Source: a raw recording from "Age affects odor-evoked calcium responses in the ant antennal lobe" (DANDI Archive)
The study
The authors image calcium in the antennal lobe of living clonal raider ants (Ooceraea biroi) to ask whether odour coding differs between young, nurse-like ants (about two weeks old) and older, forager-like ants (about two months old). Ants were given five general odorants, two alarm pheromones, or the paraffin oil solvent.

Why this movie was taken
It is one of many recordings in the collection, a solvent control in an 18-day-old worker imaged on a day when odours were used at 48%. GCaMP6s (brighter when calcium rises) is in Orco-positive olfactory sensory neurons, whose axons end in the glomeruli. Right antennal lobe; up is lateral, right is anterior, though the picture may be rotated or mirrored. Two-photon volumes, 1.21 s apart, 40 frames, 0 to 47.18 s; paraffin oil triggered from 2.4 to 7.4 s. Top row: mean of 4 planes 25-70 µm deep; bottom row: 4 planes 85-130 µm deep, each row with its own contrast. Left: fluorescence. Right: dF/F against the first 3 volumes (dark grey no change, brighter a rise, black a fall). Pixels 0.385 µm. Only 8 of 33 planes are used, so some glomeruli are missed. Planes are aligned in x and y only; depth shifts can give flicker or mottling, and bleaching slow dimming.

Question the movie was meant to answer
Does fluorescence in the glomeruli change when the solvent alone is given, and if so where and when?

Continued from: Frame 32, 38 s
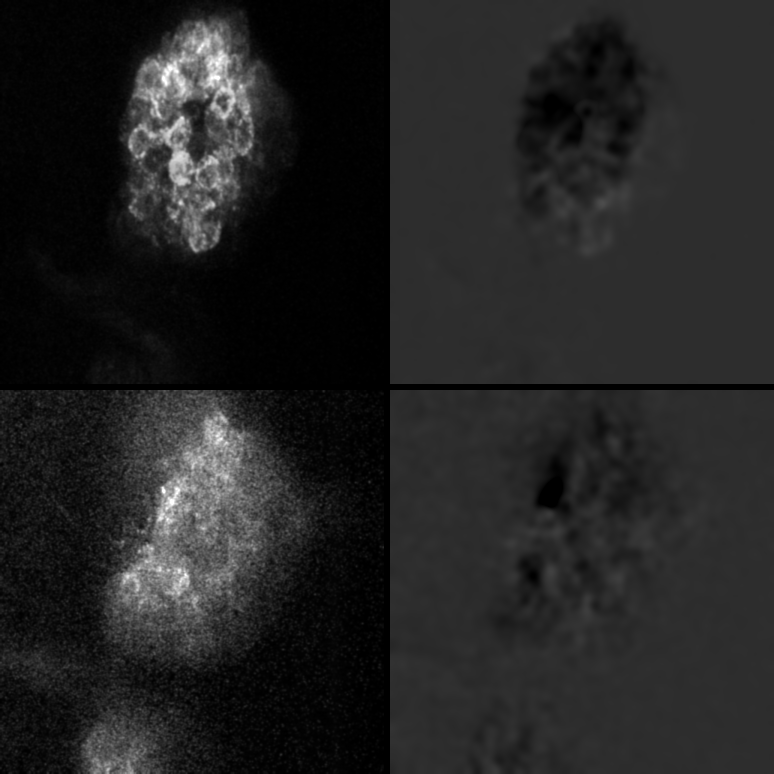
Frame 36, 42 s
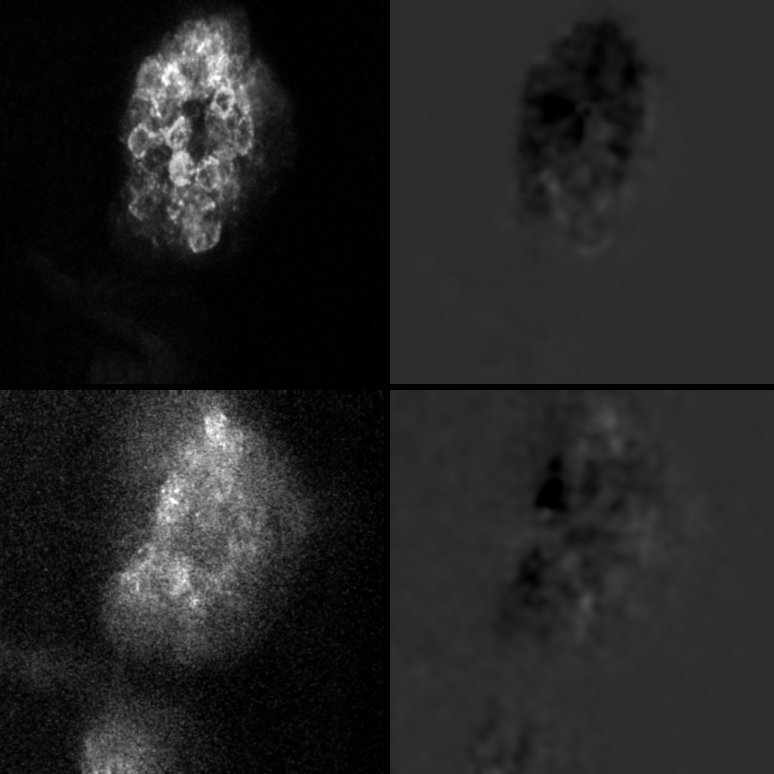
The brain has most likely been displaced a fifth time in the same way, again with no sign of solvent-driven input about 35 s after the trigger ended. At 40 s the smooth dimming of the superficial lobe breaks into the mosaic and the endmost glomerulus brightens locally. By 41 s the mosaic has gone, and by 42 s that glomerulus keeps only a faint raised rim. The gap since the mosaic at 33 s is about 7 s, similar to that between 15 and 22 s, so the movement recurs loosely every 5 to 7 s.

The deep terminals partly follow a separate course. The ring-like profiles in the lower cluster blur by 40 s and partly return at 41 s. A bright point beside them stands out at 40 s, fades, and stands out again at 42 s, when the superficial lobe is smooth. At 42 s the lateral tip and one deep flank also brighten slightly, so the deep lobe may be starting to move before the superficial one. Terminals passing in and out of the sampled planes fit this best, although brief local calcium rises are possible. The superficial dimming and upper deep dark spot persist.

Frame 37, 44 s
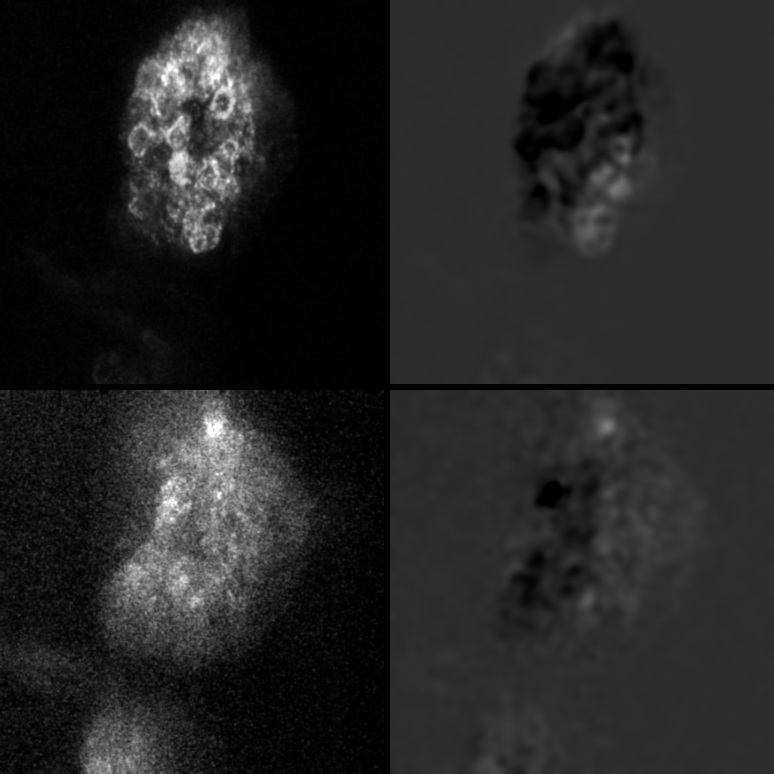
The brain has most likely been displaced again, about 36 s after the trigger ended, and this time much as it was at 7 to 8 s. GCaMP6s dims sharply across most of the superficial lobe, while the endmost glomerulus and several neighbours along the adjacent flank brighten by 15 to 20%. In the deep lobe one side falls and the other rises, also as at 7 s. Because the same arrangement appears long after the stimulus, the change near the end of the trigger need not have been caused by paraffin oil.

The rises look glomerular, as real input would, but the anatomy changes with them: a large ring-shaped glomerulus on that flank loses its outline, smaller profiles appear beside it, and the compact glomerulus by the central gap narrows again. A faint round profile also emerges in the dim flank beyond the bright glomeruli, as expected if deeper or shallower tissue entered the planes. Spontaneous input to the medial glomeruli could add to the rise, but it would not explain these outlines.

The lower deep cluster loses its ring-like texture, and terminals at the probable lateral tip condense into a brighter point. Only about 3.6 s separates this from the last mosaic, so two kinds of movement may be occurring.

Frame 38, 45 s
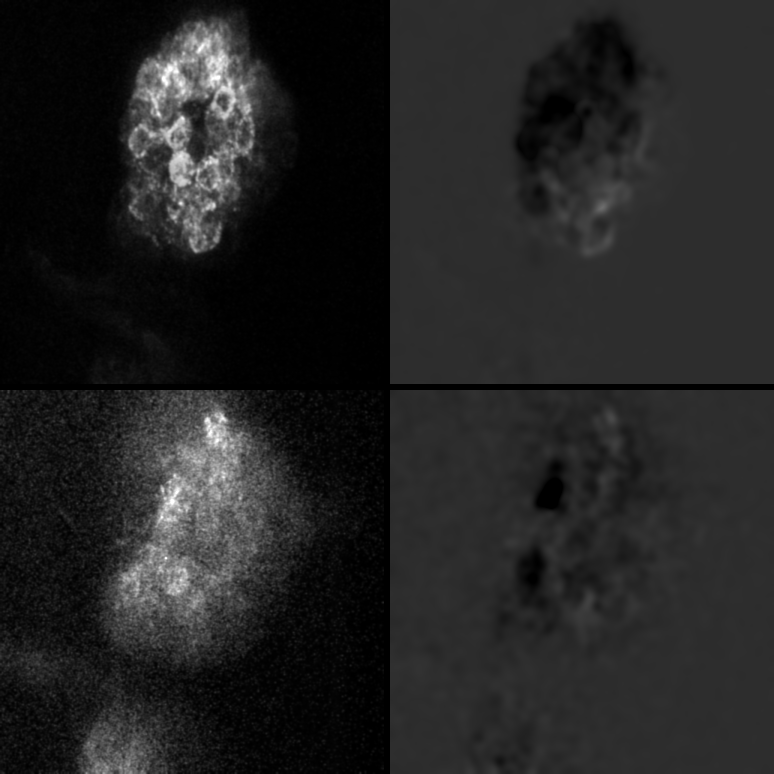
The brain has largely sprung back within one volume, so the displacement at 44 s was again brief. In the superficial lobe, the large ring-shaped glomerulus on the flank regains its outline and the compact one by the central gap rounds out. The faint round profile in the dim flank stays visible, so the return is incomplete. Most sharp rises fade, leaving a raised rim on the endmost glomerulus and a small bright patch beside it. Residual misalignment probably explains these, although slowly decaying GCaMP6s could contribute. The smooth dimming toward the probable lateral pole persists.

The deep lobe recovers structure too: terminals at the lateral tip open from one bright point into a textured cluster as their dF/F rise weakens, which makes the local calcium rise there less likely. The lower cluster resolves into ring-like profiles again, while the broad mottling contracts to two dark spots. Their persistence suggests a lasting offset, but reduced local calcium is not excluded. About 37 s after the trigger, no solvent response is evident.

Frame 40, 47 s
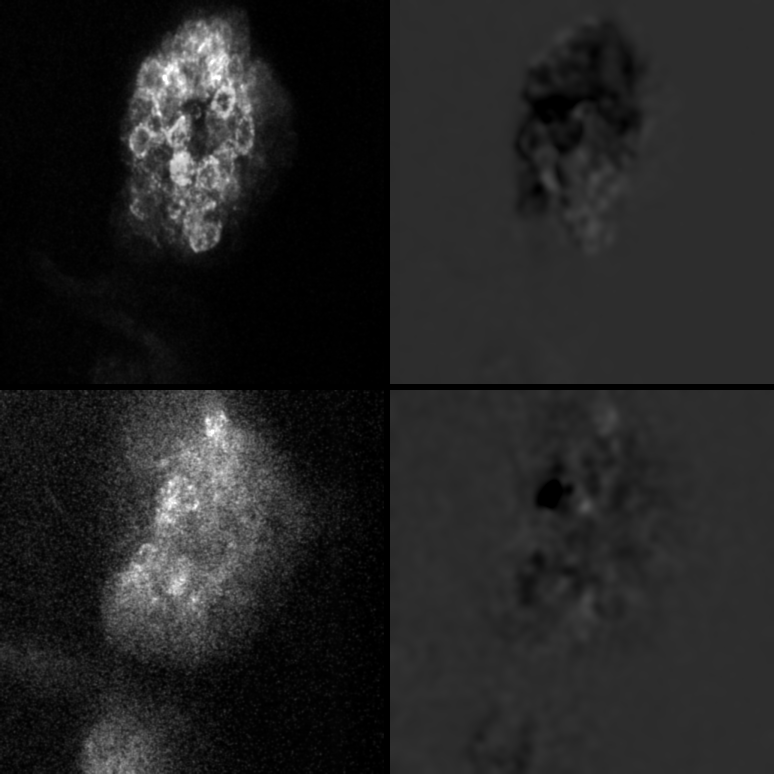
The brain has most likely begun another small displacement at the end of the recording, about 40 s after the trigger ended. At 46 s the remaining rises fade to a faint rim on the endmost glomerulus, finishing most of the recovery from 44 s. By 47 s a finer mosaic returns, but this time that glomerulus is only weakly mottled, so the tissue probably moved differently. The compact glomerulus narrows again and a small ring-like profile appears in the central gap, as expected if other terminals entered the planes.

In the deep lobe, the upper cluster opens into small rings and the lower dark spot breaks up as its terminals rearrange. Only the upper spot has therefore lasted, and reduced calcium there remains possible.

Overall, no glomerulus shows a rise clearly tied to paraffin oil in these planes. The rise at 7 to 8 s came back at 44 s without a stimulus, although weak input hidden beneath the earlier one cannot be excluded. The broad superficial dimming is different: it began abruptly at 5 s, during the trigger, and never fully reversed. Suppressed firing, an airflow-induced shift or both could have started it, and bleaching or drift probably deepened it to about 10%. Unsampled glomeruli remain untested.

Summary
Olfactory sensory neurons carry odour information from the ant's antenna into glomeruli of the antennal lobe. Calcium entering their terminals drives transmitter release and brightens GCaMP6s, so this movie reports sensory input, not the output of projection neurons. At 0 to 4 s the terminals were near rest, and resting signal outlined many superficial glomeruli as bright rims. At 5 s, during the trigger, GCaMP6s dimmed by about 3% across neighbouring superficial glomeruli, and by 5% at 6 s. Near 7 s the signal fell along one flank and rose on the other at both depths, most likely because the brain shifted. The deep lobe was near its starting state by 10 s, but the dimmed superficial flank stayed about 10% low. Brief mosaics of rises and falls, similar in arrangement, peaked at about 15, 22, 27, 33 and 40 s. At 44 s the pattern of 7 to 8 s returned, and a finer mosaic appeared at 47 s. Glomerular outlines often changed and recovered with these events, which favours displacement over firing. Superficial dimming grew to about 10% by the end, probably from depth offset and bleaching on top of the early step.

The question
Fluorescence did change, but no glomerulus showed a rise clearly tied to paraffin oil. In the same ant, isopropanol raised a compact group of glomeruli by about 15% at 5 s and 25% at 7 s, fading by about 15 s with little change in outline; nothing like that appears here. Two changes fall within or just after the trigger. The first is the broad superficial dimming that starts at 5 s. Two other ants given paraffin oil alone also dimmed abruptly in that same volume, so the dimming may be linked to the stimulus. Suppressed firing is possible, since clean air inhibits some honeybee glomeruli [PMC8691435], but airflow moving the brain would also fit. The second is the rise of about 15% at the probable medial end at 8 s, which fell to 3 to 6% by 10 s while the opposite flank stayed dim. It recurred at 44 s with no stimulus, which points to movement. Weak or brief input near 7 to 8 s could still be hidden, and unsampled glomeruli and few trials limit the conclusion.

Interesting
1. The brain probably moves in brief episodes of at least two kinds: one recurs about every 5 to 7 s from 15 to 40 s, and another occurs at 7 to 8 s and again at 44 s. Haemolymph pumping, gut or antennal muscles could drive them. I am fairly confident of movement, not of its cause. Faster imaging with a calcium-insensitive marker, alongside video or muscle recording, would test it.

2. The brightest deep cluster dims in steps, most steeply from 13 to 16 s, and ends about 30% low while its terminals rearrange into small rings. The brightest deep cluster also dimmed, by roughly 20 to 40%, in four other recordings, two with odours and two with solvent, so depth drift and bleaching are more likely than a solvent effect; reduced firing or presynaptic inhibition is possible. Alignment in depth using all 33 planes, then repeated trials with and without GABA-receptor blockers, would separate these.

3. Many superficial glomeruli have bright rims and dim centres throughout. Sensory terminals may crowd the periphery, leaving cores to other neurons. The pattern is clear, its meaning moderately so. Co-labelling sensory axons, presynaptic sites and projection-neuron dendrites would test it.

